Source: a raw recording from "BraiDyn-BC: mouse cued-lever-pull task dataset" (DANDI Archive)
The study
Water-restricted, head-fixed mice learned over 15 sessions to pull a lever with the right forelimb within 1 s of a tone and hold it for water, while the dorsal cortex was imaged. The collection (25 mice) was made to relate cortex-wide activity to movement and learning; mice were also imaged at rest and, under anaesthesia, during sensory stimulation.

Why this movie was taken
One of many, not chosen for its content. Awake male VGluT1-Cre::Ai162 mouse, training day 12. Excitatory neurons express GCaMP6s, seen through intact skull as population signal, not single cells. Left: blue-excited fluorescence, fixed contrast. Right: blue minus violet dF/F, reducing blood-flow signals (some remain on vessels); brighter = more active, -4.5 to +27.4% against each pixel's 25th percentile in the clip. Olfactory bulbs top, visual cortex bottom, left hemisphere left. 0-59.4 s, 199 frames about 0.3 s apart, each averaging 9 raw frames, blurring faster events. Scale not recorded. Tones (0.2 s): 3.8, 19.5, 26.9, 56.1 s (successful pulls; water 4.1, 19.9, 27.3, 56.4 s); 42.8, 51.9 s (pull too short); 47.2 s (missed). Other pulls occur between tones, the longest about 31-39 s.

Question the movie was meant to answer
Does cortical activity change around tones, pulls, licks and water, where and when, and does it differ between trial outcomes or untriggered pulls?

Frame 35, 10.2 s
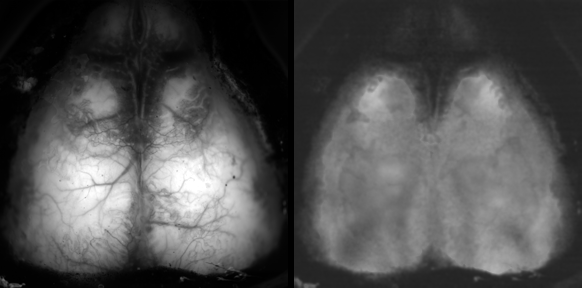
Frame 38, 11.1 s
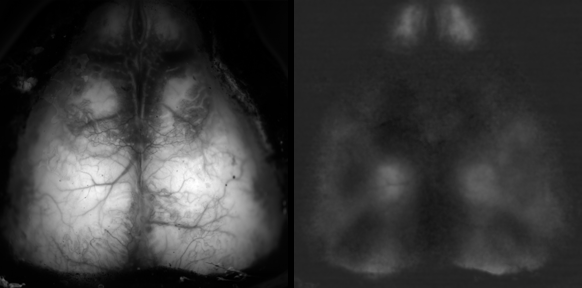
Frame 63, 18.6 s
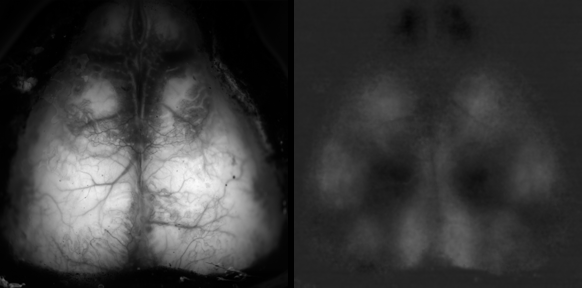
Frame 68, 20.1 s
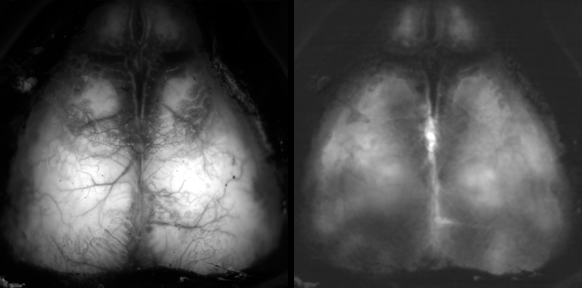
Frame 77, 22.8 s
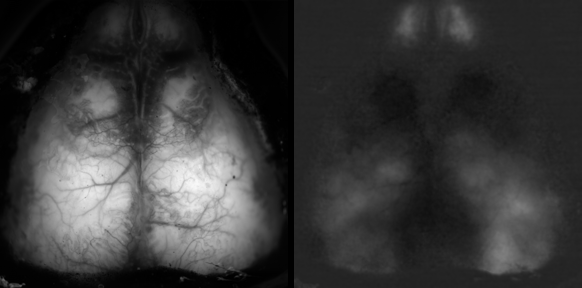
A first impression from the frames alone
Cortical states seem to follow a preferred order: midline-visual, then broad, then somatosensory patches with bulbs, then trough. Seen in the frames: 9.9 s (midline/visual with right patch lagging), 10.2 s (near-global), 11.1 s (patches and bulbs), then a trough near 12.6 s. Similar orders run 3.3-4.5-7.8-8.4 s, 18.6-18.9-21.9-22.8 s and 50.7-52.5-54.0 s. At 48.6-49.2-49.8 s, after the miss and without a pull, the first two steps occur and then everything fades without a strong patch step. Inference: the pull sequence may be one instance of a wider directional cycle, such as an arousal or movement-bout cycle, completed only when the body moves.

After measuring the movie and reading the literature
Brain activity order mostly follows lever pulls
In one-minute recordings, activity across the mouse cortex runs in one direction more often than chance around lever pulls, but the first step (midline and visual brightening) is optional, and a wider cycle independent of pulls could not be shown.

First the limits. Pulls are so frequent that a pull-independent cycle cannot be tested properly: only two analysis blocks had movement without a pull, and there is no pupil or face video. All 10 full cycles overlap a pull, but random windows of the same length would give 8 (p=0.085).

What is seen is a direction. With states set by rule, midline-visual, broad, somatosensory-with-bulbs and trough follow one another 4 times in this minute and never in reverse (0.4 expected), and 10 times forward, none reversed, in six movies from four mice. Three of the reader's four examples hold; 18.6 s does not, and 50.7 s is broken by a frontal phase. Lagged covariance is asymmetric in main and in four of five other movies. Around isolated pulls, frontal cortex rises before limb somatosensory cortex and the bulbs come last in five of six movies; rest movie other5 breaks the order.

The first step is optional. Only 24 of 59 isolated pulls have a midline-visual event just before them (8 of 11 in main). Visual cortex has no lead over somatosensory cortex; midline does.

The sequence grows with the pull. After midline-visual events, the somatosensory peak is larger when a pull follows (26 events) than when none does (13), also within movies (p=0.0002) and in main alone (10 vs 3, p=0.007). It is smaller, not absent: the three unpulled events in main still reach 6-8%. The same difference occurs outside midline-visual events, so it speaks for a pull response, not for a primed cycle. Quiet blocks show no detectable asymmetry (29 blocks, p=0.23), where equal numbers of pull-near blocks always do; weak residual asymmetry in three other no-pull tests (p=0.038-0.048) goes the other way.

Processing: 0.3 s averaging blurs all areas alike and cannot by itself order them, but the frontal-to-somatosensory lead is about one frame. The order survives in uncorrected blue signal. Black clipping and residual blood flow limit the trough. The clip's own 25th-percentile baseline shifts levels, not order. One-minute excerpts full of pulls could make a pull response look like a general cycle, which is my main concern.

Best account (about 70%): a pull-locked sequence with an optional earlier state; causes such as limb feedback, sniffing or arousal are inference. The source paper plots pull-aligned maps in Fig. 7 (captions). The nearest outside paper opened reports parietal-retrosplenial motifs one second before forepaw movement; widespread activation followed by somatosensory dominance is known for locomotion. What remains new is a small set of transition counts.

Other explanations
1. A wider autonomous arousal or movement-bout cycle: about 15%. For: 10 forward vs 0 reverse full orders; pull onset follows 25 of 40 midline-visual events vs 19.3 expected (p=0.015); full cycles' overlap with pulls is near chance; small residual asymmetry away from pulls. Against: undetected in 29 quiet blocks; 0 full orders in 2 rest movies; in no single movie is the pull excess significant (main 9 of 14, p=0.35). Not excluded, because movement without pulls is untested.
2. Unequal indicator or blood-flow kinetics producing an order: about 10%. For: bulbs are slow; the trough is where residual blood-flow and clipping matter. Against: order survives in uncorrected blue (main 3-5 forward, 0 reverse; all movies 7-9 forward, 0-1 reverse); one reverse case appears there.
3. Eye, face or head movement, or registration residue, making part of the visual flashes: about 25%, compatible with the others. For: raised frame change at 3.3 and 54.6 s, no V lead over S. Untested without eye video.
4. Pure selection by eye: rejected for direction; true for the universality of the midline-visual first step.

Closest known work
Nearest outside paper: PMC12871110 (opened): wide-field motifs in mice around spontaneous forepaw movement; retrosplenial and visual motifs occur alone, and associative (parietal-retrosplenial) motifs are preferentially active 1 s before onset. Differs: no bulbs or undershoot, no cue or reward.
PMC12307678 (opened): same dataset, pull-aligned traces and maps. Differs: no transition statistics.
PMC9671502 (opened): self-initiated lever pulls predicted from slow cortex-wide activity at preferred phases; limb somatosensory most and visual least informative. Differs: no ordered state cycle in the passages read.
PMC10120783 (opened): widespread activation at locomotion onset, then somatosensory largest in steady walking. Differs: locomotion.
PMC11484927, PMC10836715 (abstracts only): irreversibility of cortical LFP in rat and ferret.
Left as new: only transition counts over six one-minute clips from four mice, and the optional nature of the midline-visual step; no new mechanism.

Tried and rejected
Overlap of full cycles with pulls as proof of pull dependence: dropped, 10 of 10 vs 8.0 expected. 'Somatosensory step absent without a pull': narrowed to 'smaller', since 3 of 3 unpulled events in main still reach 6-8%. Right-patch lag: no consistent sign of S left-right difference. Wide pull exclusion in main: 21 frames left, uninformative. Movement without pulls: 2 blocks, cannot be run. Searches in checks gave no closer match that I opened.

